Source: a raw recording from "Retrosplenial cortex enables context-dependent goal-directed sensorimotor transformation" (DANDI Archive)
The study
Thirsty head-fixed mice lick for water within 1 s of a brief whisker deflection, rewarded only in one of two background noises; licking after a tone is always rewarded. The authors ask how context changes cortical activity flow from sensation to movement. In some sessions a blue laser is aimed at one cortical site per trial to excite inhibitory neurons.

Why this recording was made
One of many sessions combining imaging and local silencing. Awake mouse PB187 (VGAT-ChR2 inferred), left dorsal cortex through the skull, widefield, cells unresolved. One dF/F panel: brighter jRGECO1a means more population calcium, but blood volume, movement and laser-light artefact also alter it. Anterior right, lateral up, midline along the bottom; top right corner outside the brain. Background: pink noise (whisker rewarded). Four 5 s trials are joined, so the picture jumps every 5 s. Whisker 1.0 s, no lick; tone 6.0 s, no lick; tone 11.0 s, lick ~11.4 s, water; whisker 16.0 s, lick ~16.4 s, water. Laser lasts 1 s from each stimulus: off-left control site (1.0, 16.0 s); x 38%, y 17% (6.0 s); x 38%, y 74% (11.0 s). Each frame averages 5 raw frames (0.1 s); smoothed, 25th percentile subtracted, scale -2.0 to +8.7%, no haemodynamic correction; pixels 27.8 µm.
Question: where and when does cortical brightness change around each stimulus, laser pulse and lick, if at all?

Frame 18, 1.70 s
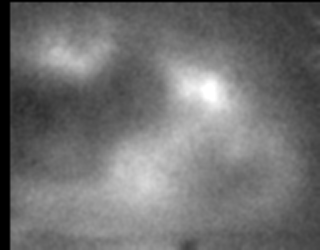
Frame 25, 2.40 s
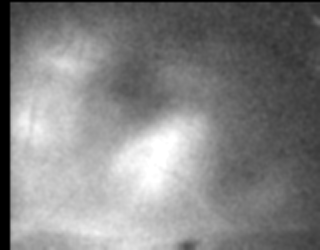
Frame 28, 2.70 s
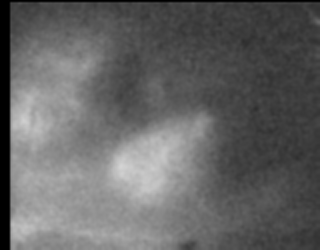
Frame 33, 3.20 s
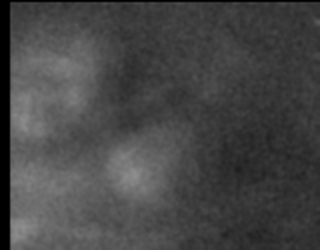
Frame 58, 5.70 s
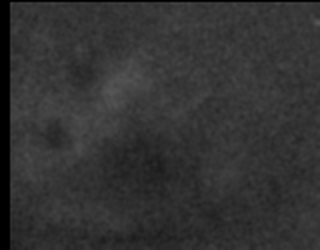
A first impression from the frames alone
One anteromedial node stays dim inside the activated frontal arc and also darkens under both on-brain laser sites. Seen: the arc curves around a dim core at 1.7, 16.4 and 17.0 s. The core at about the same place is dim at 11.9-12.1 s, is an isolated dark spot at 6.1 s, and falls within the anteromedial dark arm at 11.1 s. The notes treat these as separate events. Inference: one frontal area, possibly whisker motor cortex, may depend on drive from both silenced territories and also be left out of, or suppressed in, the movement-related activation around it. A large vessel or thicker bone over it could instead give a permanently muted signal, though muting alone would not make it darker than its surround at 6.1 s.

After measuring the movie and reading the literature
Dim frontal spot is probably whisker motor cortex
A small frontal spot brightens less than its surroundings when this mouse licks, and dips briefly in most trials when a laser silences cortex further back; its contrast rises and falls with whisker-sensing cortex, so it is probably the known whisker motor area beside the tongue and jaw areas.

The tests that would settle identity and cause (whisker video, a per-mouse whisker map, recordings, blood correction) cannot be run here. The following is pattern plus inference.

Seen: when mouse PB187 makes a lick-like response, a bright frontal arc surrounds a small core that brightens less. This holds in 6 of 6 movement events without on-brain laser in three movies, with the minimum in the same small territory. In mouse PB185 it is weak and displaced (4 of 4 lick trials, -0.30 to -0.49 %), and in the tdTomato control it is absent (0 of 2).

Three parts of the reader's account need narrowing. The core is not left out at first: it matches or exceeds its neighbours at 16.1 s. It is not suppressed in movement: it rises 1.6-2.7 % in the named frames. And the fall below the pre-laser level lasts about 0.2 s; later the core is only relatively dim. With on-brain lasers this focal fall occurs in 3 of 4 trials in PB187 and 1 of 4 in PB185, against 0 of 8 control-laser trials, with stimuli not matched.

The reader's stated refutation, a core as bright as the arc, is met in the laser-free movie: the spot becomes an isolated bright disc together with lateral whisker cortex, then the dim core within a few frames. So it is not a permanently muted patch.

Identity: the distant cortex that best follows the core's fast contrast is the whisker S1/S2 border in 5 of 5 calcium movies (r 0.43-0.82) but not in the tdTomato movie. Among frontal positions, the best follower is within 8 px of the core in 3 of 3 PB187 movies. With the nominal map, this points to whisker motor cortex inside tongue/jaw and anterolateral territory.

Against: the core alone follows whisker S1 weakly (r 0.14-0.45), the ring adds some contrast by moving the opposite way, the tdTomato contrast shows a small correlation too (0.27), and three lasers lowered whisker S1 without a focal core fall below baseline. Dependence of the core on whisker S1 is therefore untested here, as is the reader's idea of drive from both silenced territories; spread from the 11.0 s laser is open.

Nearest known work: silencing wS1 hyperpolarises wM1 and lowers its firing (PMC5196025), and the source reports widespread decreases with wS1 silencing and wM1/2 as a hub. What remains is a single-trial view of known modules, mainly in one mouse. Averaging, baseline offset and splices cannot make it, because changes were measured within trials; blood could still shape the late part.

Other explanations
Vessel, bone or opacity muting the core (about 3%): it becomes as bright as the arc (maximum 4.41 against anterior 4.13 in rec_16214051), and pixel noise, a proxy for raw brightness, is no higher (0.194 core, 0.199 ring). Raw image unavailable.
Blood or movement (about 10% as main cause): 0 of 2 tdTomato lick trials shows a dim core, but that is one movie in another mouse, and its core-ring contrast also fluctuates. Changes within 0.1-0.3 s are fast for blood; later dimness (17-18.5 s) may include it.
Active suppression of whisker motor cortex by licking (about 5%): the core still rises in every movement event measured in main.
Other frontal area, such as medial secondary motor cortex unrelated to whiskers (about 10%): not excluded without a per-mouse map.
For the laser dip only: direct or polysynaptic spread of inhibition. For the 11.0 s site the dark surround reaches towards the core, so this is open. At 6.0 s the spot is isolated, about 177 px from the laser. Movement confound: control-laser trials in PB187 also lose contrast at 0.1-0.3 s (-0.27 to -0.83) against -0.88 to -1.35 with on-brain laser, with stimuli not matched. Stray light brightens this sensor, so has the wrong sign.

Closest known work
Nearest opened: PMC5196025 (Movement Initiation Signals in Mouse Whisker Motor Cortex; passages opened). Same: wS1 inactivation rapidly hyperpolarises wM1 and lowers its firing. Differs: electrophysiology, wS1 targeted directly, no lick map. Left as new: only the single-trial picture of the whisker module as a dim core inside the lick-time arc, mainly in one mouse.
PMC13313688 (source, passages opened): same mice and method; averaged silencing maps and wM1/2 as correlation hub; lick-time dim core not described in what I read.
PMC8285666 (passages opened): widefield separation of whisker and tongue/jaw areas; there the orofacial area transiently decreases while whisker areas are active, in a delay task.
PMC6859494 and PMC5798595: abstract openings only.

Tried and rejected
Permanent mute. Core left out of the early response, or below baseline in movement. Any whisker S1 fall darkens the core: fails for three lasers. Seed map from the core after global regression: mostly local, uninformative. Projection, averaging and excerpting: 0.1 s averaging can blur order but not make a fixed spot flip sign; the 25th-percentile subtraction is one offset per pixel, and laser and lick changes were measured against each trial's own preceding 0.5 s, so neither the offset nor the 5 s splices can make them. No correction for blood or movement was applied. The display floor (-2.0 %) did not clip the core (lowest -1.55) but may shorten whisker S1 falls in main. Few excerpted trials per movie, so counts are small. Search 24 returned nothing relevant.

